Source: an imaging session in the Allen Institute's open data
# The middle layers of mouse visual cortex follow a wandering eye

A mouse with its head fixed is often treated as if its gaze were fixed too. This mouse's gaze was not. While she ran, her eye jumped about eight times a minute. During her longest rest, it slid slowly sideways until it pointed some 15 degrees from its earlier direction.

Excitatory neurons in the middle of her primary visual cortex (V1) registered all of this. A 10-degree change of gaze altered their response to a film more than running did, and far more than the passing of half an hour. When the screen was blank, nearly every surge of "spontaneous" activity followed an eye movement. Some of what looked like noise or mood in this circuit could be traced to the eye.

The recording also holds a separate surprise. Over a few tens of micrometres of depth, cells that answer small stimuli give way to cells that favour large ones.

## The circuit and the experiment

Signals from the retina pass through the thalamus and enter V1 mainly in layer 4. Layer 5, just below, pools input from the layers above and sends output to the rest of the brain. Each neuron has a receptive field, the region of the visual scene that drives it. That field is anchored to the retina, so it moves across the world when the eye moves.

This session from the Allen Institute's V1 Deep Dive project imaged one four-month-old female mouse for an hour. Her excitatory neurons made GCaMP6s, a protein that brightens when firing lets calcium into the cell. Six planes, nominally 338 to 418 µm deep, were each scanned six times a second. That range probably covers layer 4 and the top of layer 5. Many cells showed up in several planes, and the 967 detected outlines amount to about 513 distinct neurons, a sample that favours active cells. The surrounding mesh of axons and dendrites, called neuropil, gave a second signal that reflects pooled local activity. It was subtracted from each cell's own signal.

The mouse had no task. She saw drifting gratings, either filling the screen or confined to a patch, along with flashed squares, photographs, a two-minute film shown at least eight times, and five minutes of blank screen. She ran for 57% of the time, typically at 28 cm/s. Angles below assume the protocol's usual sizes, 9.3 degrees for a square and 30 degrees for the patch, and eye positions are horizontal only.

The standard results were unremarkable. Of the 513 cells, 23% distinguished among full-screen gratings, 29% among grating patches and 26% among photographs. All measurements here come from this one session, and findings from other work are marked as such.

## 1. Receptive fields are small, scattered and carried by the eye

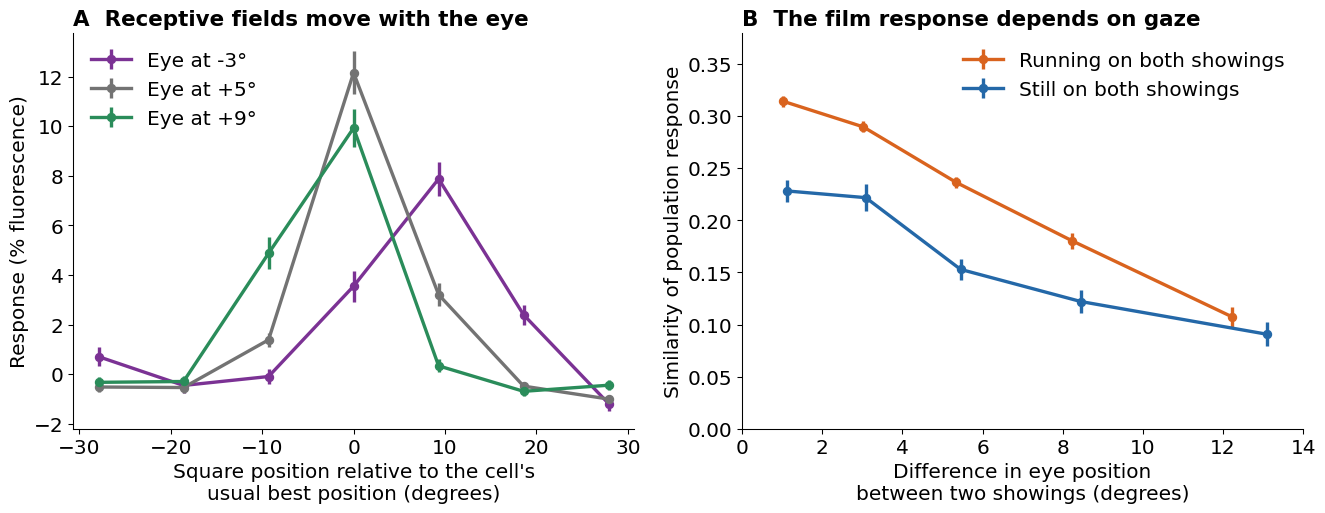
Flashed squares revealed a receptive field in 155 cells (30%), of which 108 preferred bright squares to dark ones. A typical field was about one square wide, the finest size the stimulus could resolve.

When the eye turned, the fields moved horizontally across the screen (panel A). Allowing for eye position improved the prediction of responses in a separate block of trials for 126 of the 155 cells. The shift was nearly the same in two blocks about 20 minutes apart, and it provides the scale for eye position used throughout. On that scale the median saccade, or rapid eye jump, was 8 degrees. The mouse made 8.4 saccades a minute during bouts of running, often at a break in stride, and 2.0 during rests. One ordinary saccade therefore moves a receptive field by roughly its own width.

Neighbouring cells did not watch the same spot. Cells less than about 50 µm apart had field centres a median of 16 degrees apart, against 19 degrees for cells more than 200 µm apart. Measuring the same cell twice gave a difference of only 3 degrees, so the scatter is real. The orderly map of visual space was only a weak trend at this scale.

Neighbours seldom shared favourite moments in the film either. The average correlation between two cells' film responses was about 0.02 or less at every separation from 25 µm upward, or up to 0.04 with less neuropil subtracted. The likely explanation is that each cell selects its own few inputs from overlapping thalamic and cortical axons. With such small, scattered fields, an eye movement will hand a given feature to a different set of cells.

## 2. Nearly every detected cell has its moment in the film

The film drove repeatable activity in 470 cells (92%), judged against repeats shifted in time. These included 271 of the 299 cells that showed no tuning to either kind of grating. Most cells that seemed indifferent to gratings were thus visual after all, although the longer film also gave a more sensitive test.

Most responses were weak. Among the cells that followed the film, the median correlation between two showings was 0.16, and only 108 exceeded 0.3. Even these reliable cells stayed above half their peak for a median of just 4.5 of the film's 120 seconds.

Large calcium events, abrupt brightenings of about 25% or more, were rare. The median event was a 34% rise, and in the clearest cells events faded by half in 1.4 seconds. The median cell produced 0.43 a minute over the session. In an average second of film, seven of the 513 cells began one.

These counts understate firing. The events probably represent bursts, with single spikes going unseen, and they were detected about seven times as often in the brightest third of the tissue as in the dimmest. A plausible guess is that inhibition and a high threshold keep each cell from bursting until the image closely fits its inputs.

## 3. Gaze and running shape the film response, and time barely does

The similarity of two showings can be expressed as the correlation between the patterns of active cells at the same half-second of film. With the mouse running on both occasions and her eye within 2 degrees of the same position, similarity was 0.31. With eye positions more than 10 degrees apart, it fell to 0.11 (panel B above). The disturbance of the saccade itself was not the cause. Leaving out the seconds around saccades made the fall steeper, from 0.34 to 0.06.

Running, or the arousal that came with it, had an effect of its own. With gaze matched, two still showings had a similarity of 0.23, and a still and a running showing 0.20. At their preferred moments, cells brightened by 28% during running and 18% during stillness. Yet the overall rate of large events differed little, at 0.85 against 0.74 per cell per minute. Neuropil fluctuations unrelated to the film were about one and a half times as large in stillness. Running thus seemed to concentrate activity on the right moments more than it added activity. This comparison rests on only about three minutes of stillness, half of it in one showing.

Elapsed time hardly mattered. With running and gaze matched, showings two minutes apart had a similarity of 0.31, and showings half an hour apart 0.30.

The gaze effect follows naturally from the small receptive fields. Stronger visual responses during running are well known from other work. They are often attributed to a release from inhibition, although Pakan and colleagues (2016) found that running activates several classes of inhibitory cell during visual stimulation. Matching gaze lifted the average similarity during running only from about 0.24 to 0.3, leaving most of the variability to measurement noise and unknown causes.

## 4. A drowsy eye slides off the stimulus

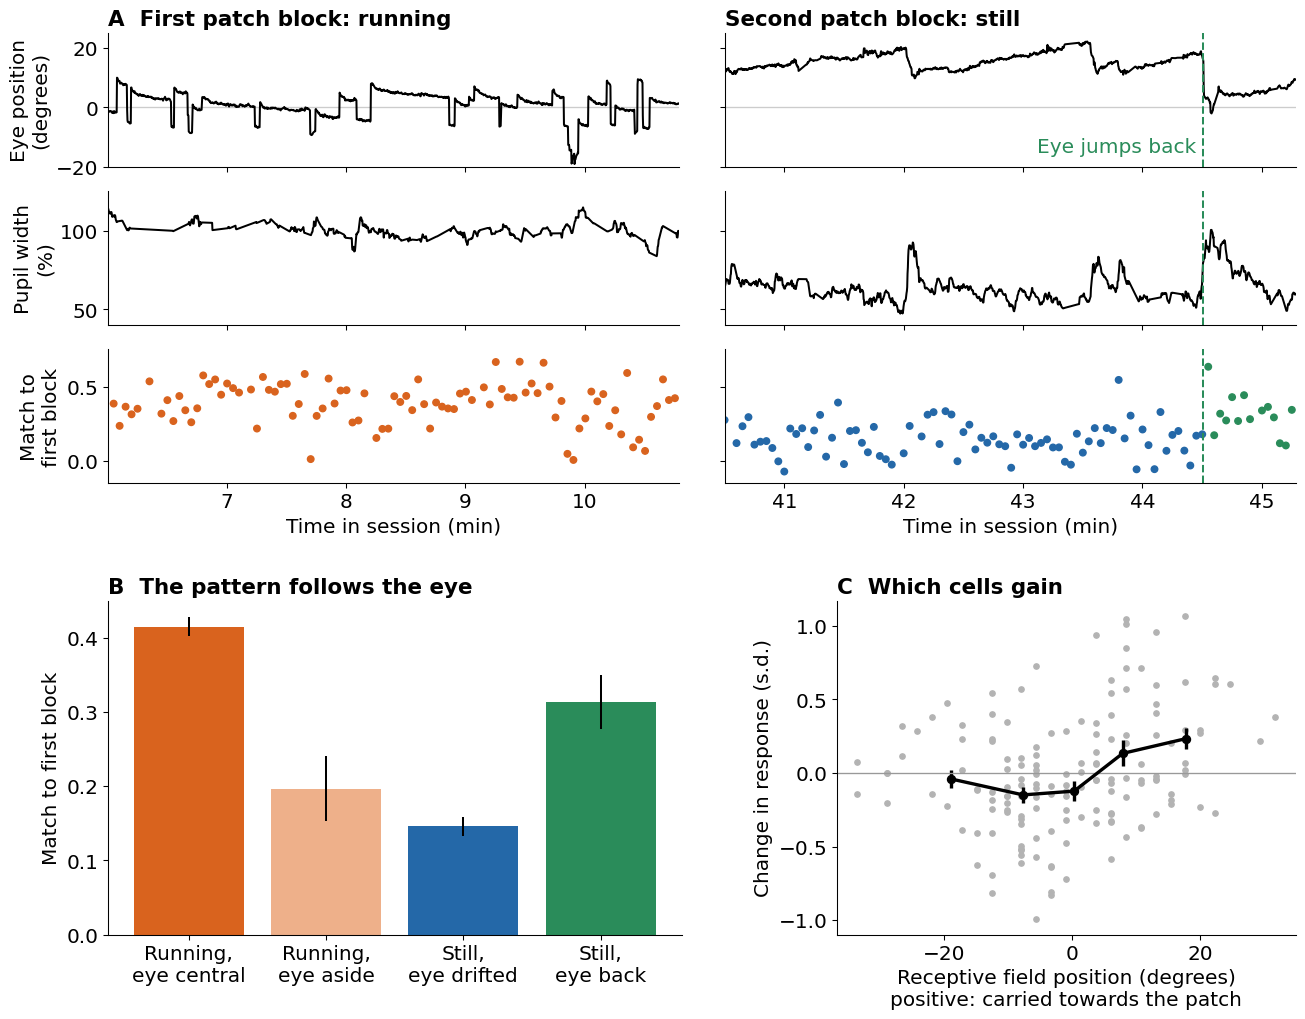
The grating patch was shown in two blocks, and the mouse happened to run through nearly all of the first and none of the second. In the second she appeared drowsy. Her pupil shrank to 62% of its earlier width, and the opening between her eyelids to about two thirds of its earlier area. The number of cells tuned to the gratings within a block fell from 89 to 39. It would be easy to credit all of this to arousal acting on the cortex.

But her eye had also moved (panel A). During this eight-minute rest it crept in one direction at 5 to 11 degrees a minute, and was pulled partway back whenever the pupil briefly widened. For most of the block it sat about 15 degrees from its earlier position, a distance equal to the radius of the patch. Rest did not always do this. In two rests of about four minutes, during full-screen gratings, the eye mostly stayed near centre.

The population response tracked the eye (panel B). A single trial's pattern can be scored by its correlation with other first-block responses to the same grating. This match was 0.42 during running with the eye central, and 0.15 during stillness with the eye adrift. Then, about 45 seconds before the block ended, the eye jumped most of the way back while the mouse stayed still. Over the remaining 14 trials the match recovered to 0.31, higher than in any earlier run of 14 trials in that block. It was still 0.28 in the nine of those trials in which the pupil had shrunk again. The lids had reopened too, but earlier trials with equally open lids and the eye adrift matched poorly (0.13).

Other observations agree. In 12 first-block trials when the eye was aimed about 10 degrees to the other side, mostly around saccades, the match fell to 0.20 despite a wide pupil. Full-screen gratings, which the eye cannot slide off, evoked equally repeatable patterns whether the mouse ran (0.33) or sat still with a small pupil (0.32). And cells whose receptive fields were carried towards the patch tended to gain responses, while those near its centre or carried away tended to lose them (panel C; rank correlation 0.26, p = 0.001).

Gaze may not explain everything. That last correlation is modest, the recovery was incomplete, and it rests on a single return of the eye. Trials with the eye adrift also matched one another poorly (0.20), but the drift had cut the share of mapped fields inside the patch from roughly 70% to half. The likeliest reading is that drowsiness acted largely by changing the image on the retina, perhaps with a smaller direct effect on the cortex. That the drift reflects slackening drive to the eye muscles is a guess.

## 5. On a blank screen, the surges follow saccades

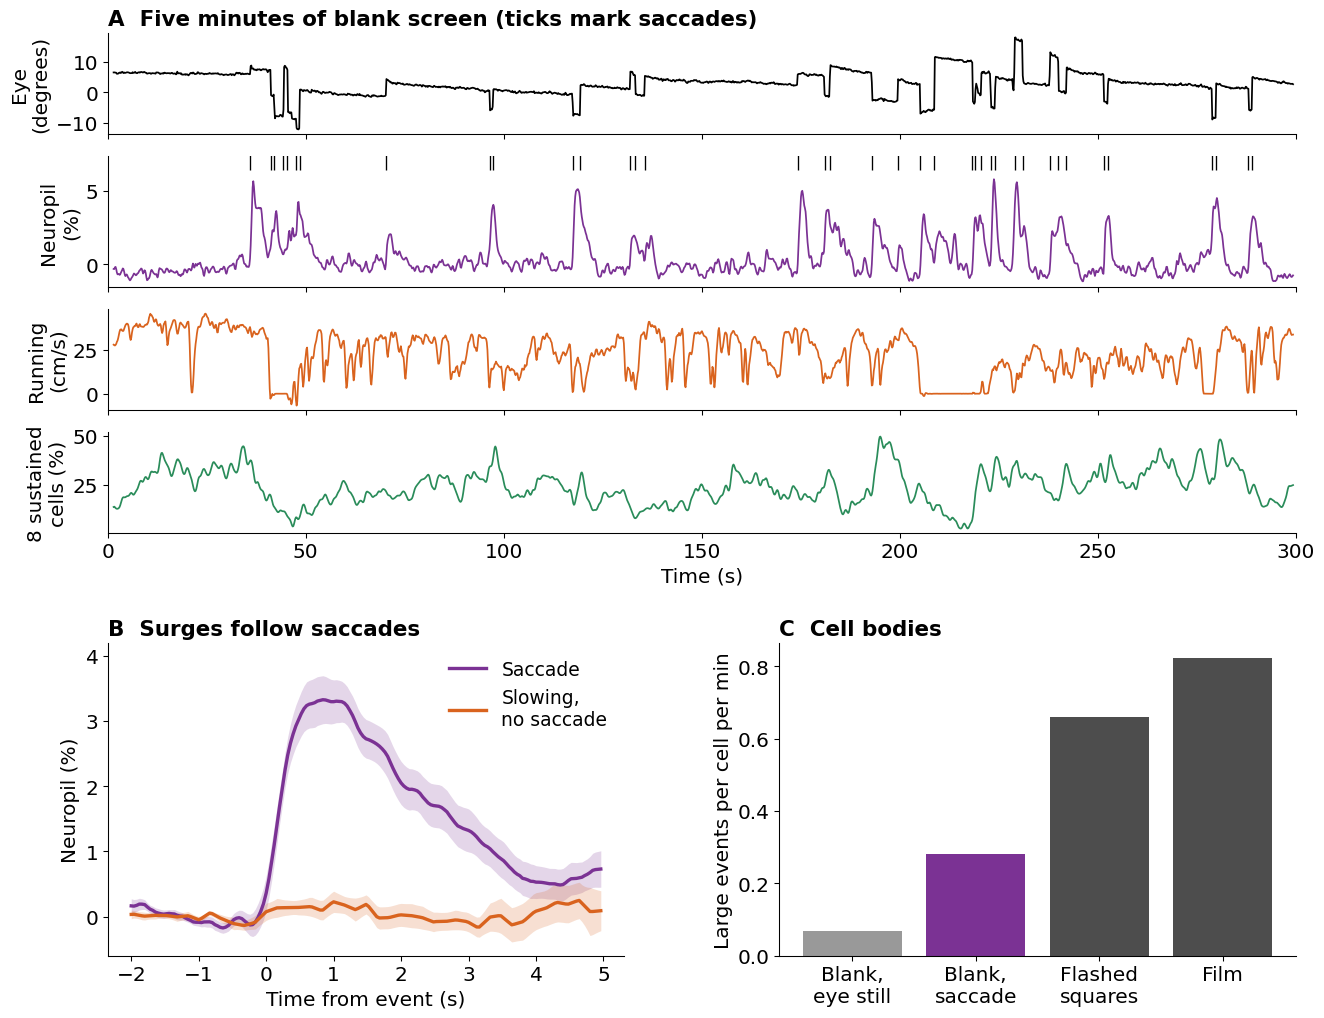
The mouse ran through 90% of the blank period, and the circuit was remarkably quiet. Cells produced 0.12 large events per minute, against 0.82 during the film, and 81% produced none at all. The neuropil signal lay almost flat, apart from 19 distinct surges.

Eighteen of those 19 surges peaked within 1.5 seconds of a saccade, where chance would give about four (panel A). After a saccade that ended a steady gaze, the neuropil brightened by 3.3%, reaching half that height in about 0.2 seconds (panel B). This is about as large as its response to a high-contrast grating patch during running, 3.6%. The timing of the 38 saccades predicted 55% of the neuropil's variance in held-out stretches. Running predicted at most 15%, and pupil size none.

Saccades often coincided with a break in stride, which might have jolted the brain or signalled a change of movement. However, 18 sharp slowdowns without a saccade produced almost nothing (0.15%), while five saccades without a marked slowdown produced the full surge (2.9%). The surge was larger in brightly labelled tissue, in the same proportion as a visual response, so it was not stray light.

Cell bodies took part as well. Their event rate rose about fourfold after saccades, from 0.07 to 0.28 per minute (panel C). The 19% of the time surrounding saccades held 45% of all events. Still, this rate was only a third of that during the film. The saccade signal may mostly nudge the cells, and a small response shared by all of them would be subtracted along with the neuropil.

Other work offers a mechanism. Miura and Scanziani (2022) showed that mouse V1 responds to saccades even when the retinas are silenced, through input from the pulvinar, a higher-order part of the thalamus. The surges here may reflect that internal message. The few saccades made after the screen apparently went dark at the end of the session also came with surges, which fits. But this session cannot exclude visual drive from the edges of the screen sweeping over the retina, or signals from other movements that accompany saccades.

## 6. A few cells are most active when there is nothing to see

Against that quiet background, eight cells (1.6%) held a sustained level of activity higher than their average in any stimulus block (bottom trace of panel A above). They sat 25% above baseline while the mouse ran before the blank screen, but only 4% above it while she ran before full-screen gratings. Cells picked out in the first half of the blank period kept up their activity in the second. Seven of the eight dropped during pauses in running, which totalled under half a minute, taking the group mean to 12%.

These cells behave as if running excites them and visual contrast suppresses them. One candidate source is disinhibition by VIP interneurons, which other work has found to be active during running and suppressed by high contrast (Millman and colleagues, 2020). Brightness is another candidate. Both stray light and an 8% constriction of the pupil indicate that this blank screen was brighter than the grey between stimuli.

Pairs of cells that liked the same moments of film were barely more likely to fluctuate together on the blank screen, with a correlation of 0.04 between the two measures. But with so few events, pair relationships were hardly repeatable even within the blank period (0.07). The session therefore cannot tell whether visual patterns recur spontaneously.

## 7. Near 400 µm, the preference flips from small stimuli to large

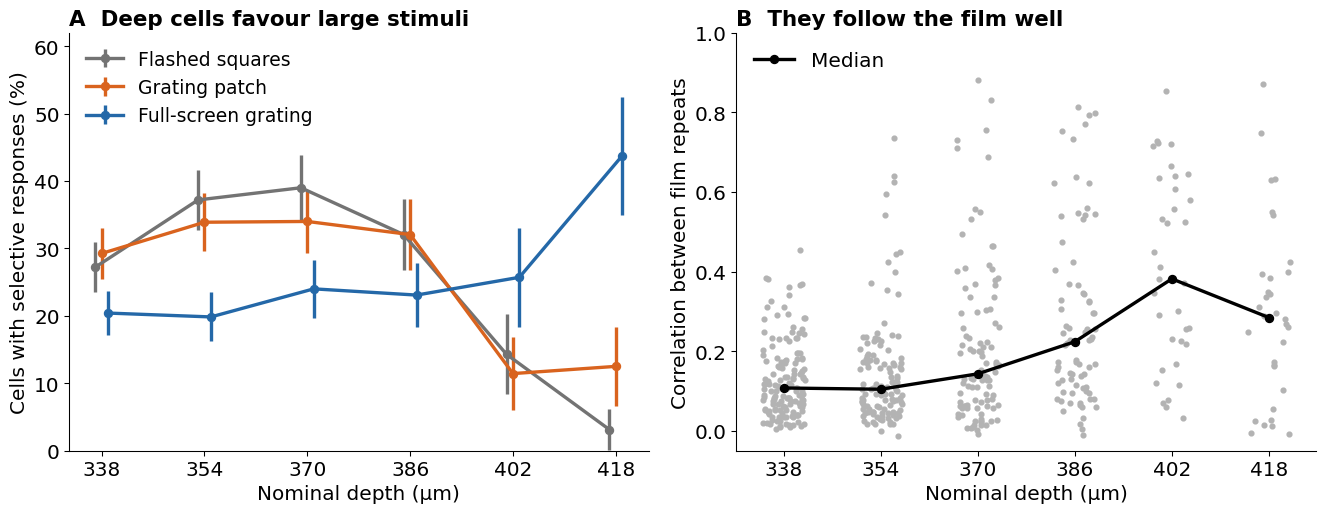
Among the 446 cells in the upper four planes, 33% had a receptive field mapped by small squares, 32% were tuned to the grating patch and 22% to full-screen gratings. Among the 67 cells in the two deepest planes, the order reversed, to 9%, 12% and 34% (panel A). Cells tuned only to the patch outnumbered those tuned only to the full screen by 91 to 44 above. Below, they were outnumbered 4 to 19.

The flip came mainly from a loss of responses to small stimuli. With the mouse running, the best patch brightened upper cells by an average of 5.8% and deep cells by 1.0%, while the best full-screen grating brightened both by 4.9%. The difference was much less clear in the drowsy patch block.

Deep cells are harder to see, but poor signals cannot easily explain a loss for one stimulus and not another. Shallower cells of matching signal quality and position would predict about 13 deep cells tuned to full-screen gratings, and there were 23. They would predict about 17 with mapped receptive fields, and there were six. Deep cells also followed the film more reliably, with a median correlation between showings of 0.31 against 0.13 (panel B). Their outlines were about a third larger in area than those in the top two planes. Both reliability and size climbed gradually, and were already raised at 386 µm.

This is what one would expect on crossing from layer 4 into layer 5. Layer 4 cells, driven by compact thalamic inputs, would respond to a small stimulus and be inhibited when it spreads into their surround. Larger layer 5 cells, pooling many cortical inputs, would need a broad stimulus and respond to it more dependably.

That assignment is an inference. No anatomical marker confirms the border, and the dividing depth was chosen after seeing the data. Blur can enlarge deep outlines and makes each cell's depth approximate, and probably only the more active deep cells were detected, which could inflate their reliability. If the reading is right, the way this cortex samples visual space changes markedly within a few tens of micrometres.

